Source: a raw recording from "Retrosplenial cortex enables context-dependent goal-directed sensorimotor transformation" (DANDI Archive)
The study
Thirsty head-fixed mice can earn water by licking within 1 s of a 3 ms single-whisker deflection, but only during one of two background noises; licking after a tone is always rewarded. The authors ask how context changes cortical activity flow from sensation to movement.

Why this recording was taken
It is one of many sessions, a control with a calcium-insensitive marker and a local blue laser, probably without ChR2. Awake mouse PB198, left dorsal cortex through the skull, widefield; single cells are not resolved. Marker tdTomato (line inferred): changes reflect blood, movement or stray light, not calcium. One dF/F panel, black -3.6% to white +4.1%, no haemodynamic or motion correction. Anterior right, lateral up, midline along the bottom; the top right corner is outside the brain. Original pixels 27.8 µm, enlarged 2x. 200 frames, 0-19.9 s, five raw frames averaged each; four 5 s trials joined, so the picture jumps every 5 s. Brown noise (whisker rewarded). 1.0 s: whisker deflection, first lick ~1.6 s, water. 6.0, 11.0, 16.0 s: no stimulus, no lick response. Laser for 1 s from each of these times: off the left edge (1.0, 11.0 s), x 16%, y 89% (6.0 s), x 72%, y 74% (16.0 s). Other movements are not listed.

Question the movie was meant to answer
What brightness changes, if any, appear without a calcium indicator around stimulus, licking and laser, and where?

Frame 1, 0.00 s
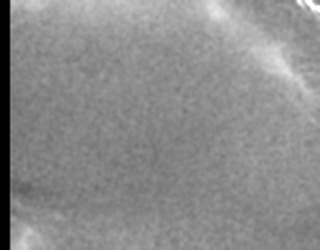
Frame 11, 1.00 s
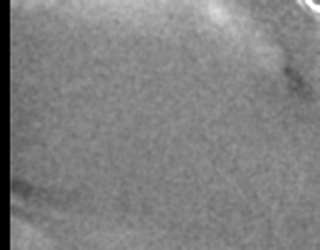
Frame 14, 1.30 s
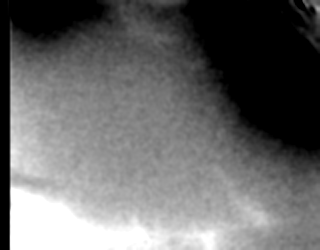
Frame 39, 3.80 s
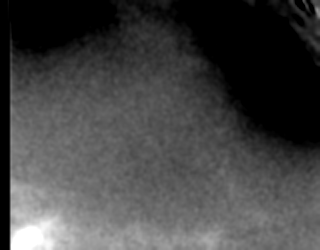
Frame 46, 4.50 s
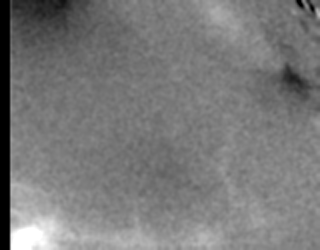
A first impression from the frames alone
Frontal dimming appears within about 0.1 s of the whisker deflection. Frames: the 1.00 s frame has a small dark notch at the anterior end of the frontal edge, and by 1.10 s it is a large area beyond the dark limit. Each frame averages five raw frames, so the 1.00 s frame probably already includes up to about 0.1 s after the deflection. Established: arteriolar dilation is too slow and tdTomato does not report calcium. Inference: a short-latency whisker, face or postural reaction moves the head or brain well before the first detected lick at about 1.6 s. In a calcium session it could overlap the sensory-to-motor window. With one stimulus trial, coincidence is possible, because similar notches occur without stimulus.

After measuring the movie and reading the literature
Lick-linked movement darkens frontal brain image early
In two mice whose brain glow cannot report nerve activity, the front edge of the image darkened within about 0.3 seconds of a whisker flick or tone in all 6 trials that ended in a lick and far less in 13 trials without one, probably because starting to lick shifts the brain or head slightly.

The deciding test, aligning the dimming with jaw and whisker video in raw frames, could not be run, so the cause below is inferred.

The frontal dimming itself is real. In the one whisker-lick trial of the main movie, the anterior frontal edge falls by 1.65% in frame 11 (about 0-80 ms after the deflection) and is beyond the dark limit in frame 12. It is the largest fall in the clip; spontaneous ones reach -2.8%. Five-frame averaging prevents finer timing, and clipping distorts the size, but a nearly unclipped inner region shows it too.

Its meaning differs from the first reading. Across the tdTomato movies the fall follows licking rather than the whisker: 6 of 6 lick trials fall by 4.3-7.1% within 0.3 s, including one tone trial, whereas 13 of 13 no-lick trials, five of them whisker misses, change by no more than -1.5%. The laser was on in ten of those no-lick trials. The pattern, dark anterolaterally and bright medially, matches two spontaneous falls (r 0.86, 0.90) and the other mouse's tone trial (r 0.86), but not laser alone (r 0.19). Displacement of the brain or head at lick onset fits best.

The evidence has limits. There are two mice, and only one lick trial in PB198. Lick and no-lick trials share a movie in just two cases; stratified by movie, p is 0.06. In the jRGECO1a mouse 0 of 3 lick trials show a comparable fall, so the effect is not claimed beyond these two tdTomato mice. Smaller spontaneous falls also occur without licking.

The timing is less surprising than it seemed. The listed first lick is spout contact; the paper puts jaw opening at 103 ms, near the steep fall between frames 11 and 12. Only the weak notch in the 0-80 ms bin is earlier, and it appears in 1 of 6 lick trials. A whisker reflex or a chance twitch is not excluded there.

The source paper says that sensory-evoked dynamics are absent in tdTomato controls and argues that orofacial movement does not explain its context effects; I could not see its figures and found no mention of this darkening. The nearest paper opened, PMC12119086, already names licking among the strongest drivers of brain movement. What is left as new is place and timing in six trials. The finding is a caution for lick/no-lick comparisons after about 100 ms: retrosplenial brightness rises slightly in lick trials (+0.52% against +0.20% at 0.1-0.18 s, overlapping), but not in the 0-80 ms bin. It does not undermine the paper's averaged divergence at 60 ms.

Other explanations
1. Whisker-evoked reflex or startle independent of licking: about 12% as main cause. Against: 5 of 5 tdTomato whisker misses lack a fall of this size and 1 of 1 tone lick trial has it. Not excluded for the 0-80 ms notch. One no-laser miss fell -1.5% at about 0.3 s.
2. Arousal or postural movement that both precedes licks and moves the brain, not the jaw itself: about 15%; not separable without video.
3. Coincidence: about 5% for the main trial alone; unlikely for six.
4. Laser light or galvo: about 1%. The laser is on in all 16 laser trials and only the 6 lick trials fall.
5. Coil artefact: about 1%. Tone repeats it, misses do not.
6. Blood volume in the first 0.2 s: about 2%; too fast (established). Later dimming may include it (inference).
7. Display, averaging or splicing: about 1% for existence; see observation details.

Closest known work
PMC12119086 (opened) is nearest: it says body movements move the brain relative to the skull, with locomotion onset, chewing and licking the strongest drivers, and measures changes in inert GFP. Same: inert-marker change with movement, licking named. Differs: no whisker-to-lick task or timing against stimulus.
PMC8285666 (opened): whisker-to-lick widefield with tdTomato controls; no clear whisker response, some positive intrinsic signals in midline and frontal regions. Differs: averaged, frontal sign positive, attributed to intrinsic signal.
PMC13313688 (opened): source paper; jaw latency and tdTomato controls, not this signal.
PMC8802326 (abstract opening only): fidgeting drives neural and haemodynamic signals.
PMC13326863 (abstract opening only): whisking accompanies whole-body twitches.
Left as new: only the example's place (frontal edge) and timing (0.1-0.3 s after the stimulus, before spout contact) in 6 lick trials of 2 mice.

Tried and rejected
- Laser cause: no fall in 10 no-lick laser trials, one of which had a baseline partly at the floor. Rejected.
- Whisker-specific cause: 5 misses and 1 tone; not supported.
- Pre-stimulus start in the main trial: none seen.
- Clipping as the source of the separation: an inner, nearly unclipped ROI keeps it complete in tdTomato, 6 against 13. In a small ALM ROI it is also complete but narrow (-1.35 against -1.11%).
- Early 0-80 ms response as a general feature: 1 of 6; rejected.
- Generality to jRGECO1a: 0 of 3; not shown.
- Not runnable: raw-frame timing, jaw/whisker video alignment, session averages.
- Literature searches for lick-driven brain motion in widefield: no closer case.

